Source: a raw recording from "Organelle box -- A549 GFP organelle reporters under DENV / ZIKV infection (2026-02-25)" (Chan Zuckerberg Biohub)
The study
Live A549 human lung adenocarcinoma cells, each well with one GFP-tagged organelle marker, were imaged every 6 h on a spinning-disk confocal, either uninfected (two wells) or with Dengue or Zika virus. The collection allows organelles and cell shape to be compared across conditions.

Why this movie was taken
It is one of 9 fields from the Dengue well C5 with the Golgi marker; comparable fields exist for Zika (D5) and uninfected controls (A5, B5). It was not chosen for what it shows and may be uneventful. Left panel: GFP-GOLGA2 (Golgi apparatus), maximum projection that may not span the full cell depth, gamma 0.7, fixed contrast, brightest parts can saturate. Right panel: label-free phase of the same field, one plane. Only a minority of cells on this plate appear to carry the tag, and no channel reports which cells are infected. 0.352 µm per pixel. Four frames, at 0, 6, 12 and 18 h after the first; filming began a few hours after virus addition, dose not given. Cells can move, divide or detach unseen between frames. No correction for bleaching, drift or focus.

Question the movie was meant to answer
Do the Golgi marker's brightness and arrangement, and the cells' shape and number, change over 18 h in a Dengue-exposed well, and if so in which cells?

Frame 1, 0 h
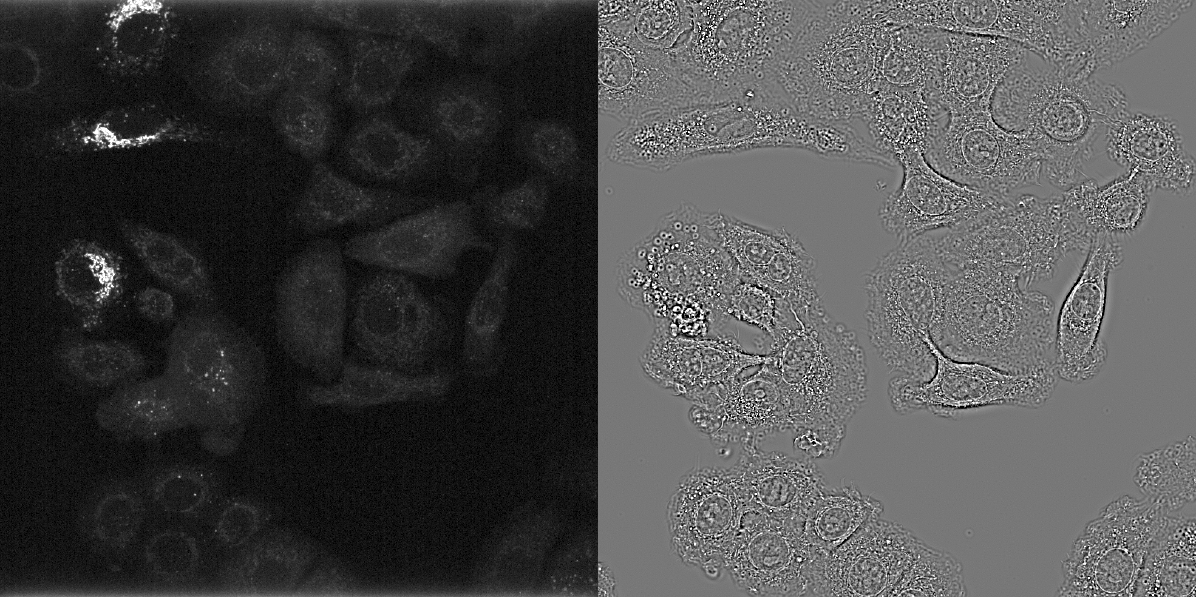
These A549 lung epithelial cells use the Golgi to process and sort cargo from the ER. GOLGA2 (GM130) is a cis-Golgi matrix protein that helps tether incoming vesicles and link stacks into a ribbon, which microtubules and dynein normally gather beside the nucleus. From other work, dengue replicates on ER-derived membranes and buds into the ER, and its particles then mature through the Golgi, where furin cleaves prM. The experiment asks whether that burden alters Golgi arrangement or cell survival.

Only three cells clearly carry abundant tag, and their Golgi is still largely gathered beside the nucleus: a crescent in a cell of the left-hand cluster, a long band flanking the nucleus of the elongated cell, and a dense mass in the cell cut off at the upper edge. Small outlying elements accompany these ribbons, which is compatible with ordinary trafficking. Two dim neighbours hold only scattered puncta, perhaps weak expression or autofluorescent lysosomes; the remaining cells' faint haze says little about their Golgi.

Most cells are spread and attached in islands. The crescent-bearing cell is the exception, with round, vacuole-like bodies and a dark granular clump in or on it, probably stress or adhering cell remnants. Nothing yet identifies infection, and hours-old exposure means this is not a pre-virus baseline.

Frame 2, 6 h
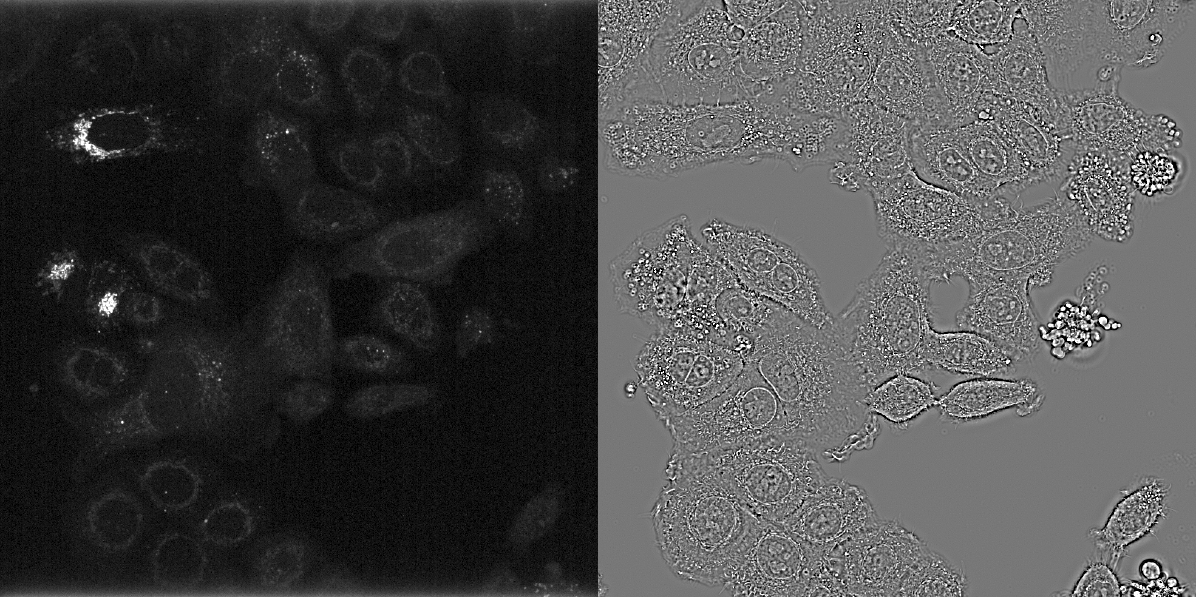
The clearest Golgi change is in the left-hand cluster, where the single crescent has become two compact masses roughly 20 µm apart. Mitosis probably produced this, since the Golgi normally disperses and then reassembles in each daughter: where one nucleus lay, two now seem pressed together across a curved seam, with a mass on the outer flank of each. A cell that failed to separate after mitosis could look similar. The vacuolated region stays attached, and the dark clump has broken into looser granules, whose origin remains unclear. The elongated cell keeps a connected-looking Golgi, now wrapped around its nucleus and heaviest at one end, so it has been rearranged rather than dispersed. The upper-edge cell's Golgi is no longer in view; its fate is unknown.

Division also continues among untagged cells. At the lower edge of the central island, two narrow cells are joined end to end by a thin bridge, probably newly separated sisters, and a close nuclear pair has replaced a single nucleus in the upper island.

Meanwhile, cells on the right are dying: the slender cell beside the central island is now a cluster of blebs, probably apoptotic, with other blebbed bodies above it and in the lower-right corner, where the remaining island has retracted. None of these cells carried abundant tag, so Golgi change cannot be tied to death, or either to dengue.

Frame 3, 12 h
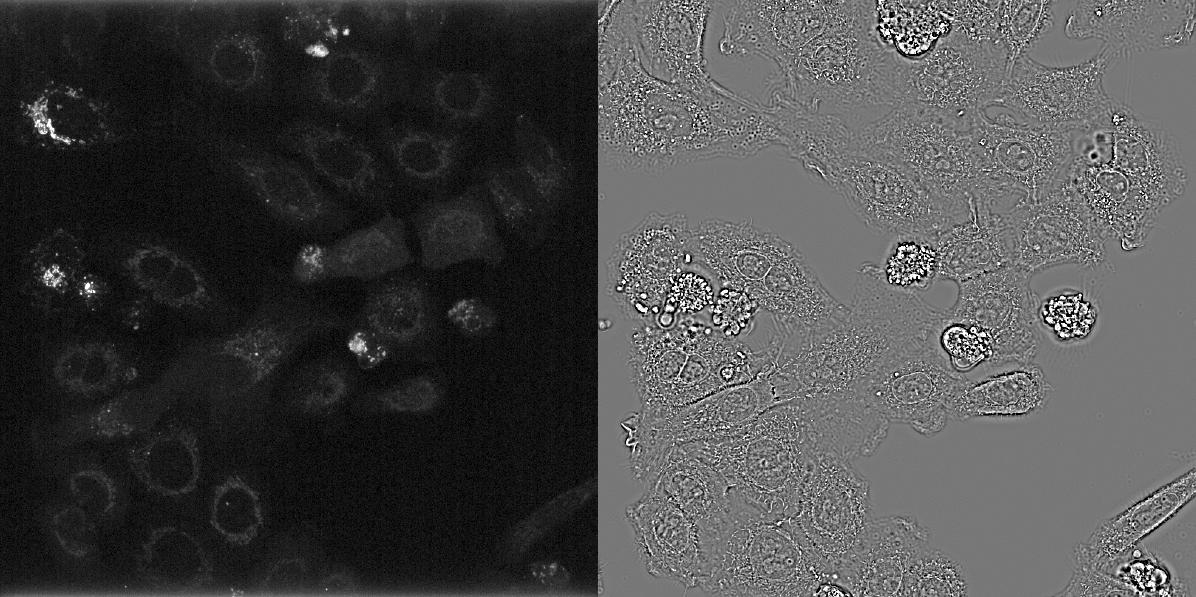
Cell death has spread from the right side into the middle, the left cluster and the upper edge. About eight compact, blebbed bodies now sit on or between spread cells, against about three at 6 h, consistent with apoptotic cells rounding up, though one 6 h body has gone, so remnants may also be drifting. In the left cluster, a blebbed body coincides with one of the two Golgi masses, now reduced to bright dots. The other mass resolves into distinct puncta beside a nucleus in a cell that remains spread, but covers about the same area as before, so it has not clearly dispersed. These diverging fates favour two cells over one split ribbon. In other apoptotic cells, caspases cleave golgins and break up the ribbon; that may be happening here. The small untagged neighbour has probably died too.

The elongated cell survives with thick, connected Golgi cords on one side of its nucleus and mostly puncta on the other, again suggesting remodelling.

Division goes on beside death: in the lower-left island two nuclei, each with a facing perinuclear crescent, have replaced one, raising the count there from four to five.

Several dead bodies outside the tagged cells also glow, so brightness there may be autofluorescence. One lower-right cell has lengthened again, so retraction was not necessarily fatal. Without infection labels, dengue remains only a possible cause.

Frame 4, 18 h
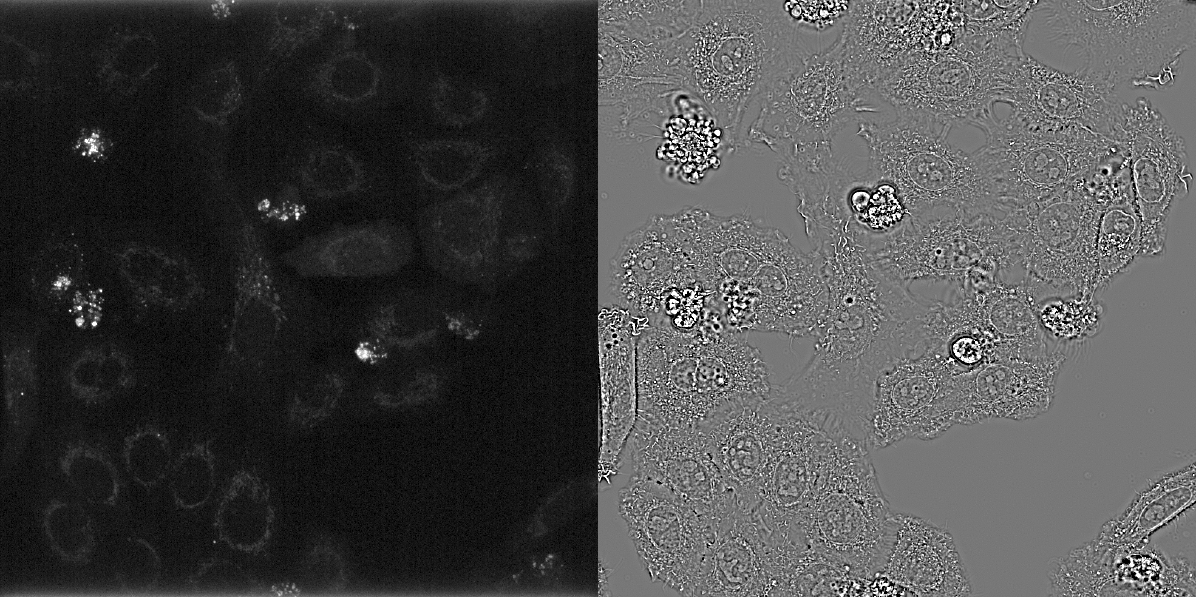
The elongated cell, the last with a thick, connected Golgi, has probably died. About 17 µm from its former Golgi position is a blebbed, apoptotic-looking body holding only a knot of bright dots, although six unseen hours leave room for a mistaken identity. Caspase cleavage of golgins could explain this fragmentation, with the Golgi breaking up during death rather than causing it. The earlier rearrangement may have been ordinary remodelling or an early sign of stress.

In the left cluster, the dead cell's remnant persists as bright vesicle-like blobs. Its probable sister still looks spread, but its juxtanuclear cluster is smaller and holds about half the signal, so the Golgi may have compacted, lost tagged protein or partly left the imaged depth.

The population is not collapsing. The two narrow cells at the central island's lower edge have flattened, and the lower-left island has gained another nucleus, now six, with a close pair where one lay, suggesting a further division. Death remains scattered among healthy-looking neighbours. Three uninfected fields filmed the same way show almost no such bodies although strongly tagged cells persist there, while another field of this well has several. That weakens imaging or tag overexpression as sufficient causes and makes something about this well, infection included, more likely; one well cannot prove dengue.

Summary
The Golgi receives cargo from the ER and sorts it onward; GOLGA2 helps hold its stacks beside the nucleus. From other work, dengue assembles in the ER and matures through the Golgi, so infection could burden this route. At 0 h, three strongly tagged A549 cells had juxtanuclear Golgi. By 6 h, the left-hand crescent had become two masses about 20 µm apart, probably in two daughter cells, while the elongated cell's Golgi wrapped around its nucleus. The upper-edge cell could not be followed. Cells without abundant tag were already blebbing and dying on the right.

By 12 h, death was more widespread. One of the two masses lay in a blebbed body, and the other had become punctate, without clearly spreading, in a cell that stayed flat. By 18 h, the elongated cell had probably died, leaving a knot of dots, while the surviving probable sister's Golgi was smaller and dimmer. Untagged cells kept dividing: the lower-left island went from four nuclei to five and then six, and two narrow, probably newly divided cells in the central island flattened.

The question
Partly. Golgi arrangement changed in the few strongly tagged cells: one crescent became two masses (0–6 h), one mass broke into dots in a dying cell (12 h), and the elongated cell's Golgi remained connected through 12 h but was probably fragmented in its remains at 18 h. Brightness shows no reliable population trend, because signals saturate and corpses glow. Strongly blebbed bodies rose from one doubtful clump at 0 h to about three, eight and ten, while many cells stayed spread and some divided; no net change in cell number was established. A second field of the Dengue well showed several such bodies from 6 h, three uninfected fields almost none, and one Zika field some only at 18 h. Excess death in the Dengue well is therefore likely, but each condition has few wells and infected cells cannot be identified, so dengue is not proven as the cause. Death by 6 h would be early: in other work, dengue-infected A549 cells showed eIF2α stress signalling at 24 h, peaking at 48 h (PMC2045667).

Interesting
1. The surviving probable sister kept a juxtanuclear Golgi after the other cell died, but by 18 h it was smaller, with about half the signal. It may have compacted, lost tagged protein or shifted in depth. Confidence in any biological change is low, given one cell and a projection that may be incomplete. Imaging every 10 minutes through the full depth, with nuclear and microtubule markers, would test lineage and remodelling.

2. Dead bodies stayed within the outlines of spread neighbours at 12–18 h, notably in the central island and left cluster. Neighbours may be engulfing them, as airway epithelial cells can (PMC7448217), or the bodies may simply rest on top. Confidence in engulfment is low. Z-stacks with membrane and acidification dyes would distinguish these.

3. By 18 h, the brightest signal lay mainly in corpses, including some from cells without obvious tag. Dying cells may be autofluorescent or concentrate weak tag. I am confident of the pattern, not its cause. Strongly tagged cells persist in the uninfected fields, so strong tagging alone does not explain death. Untagged cells, spectral imaging and a death dye would separate the sources of glow.

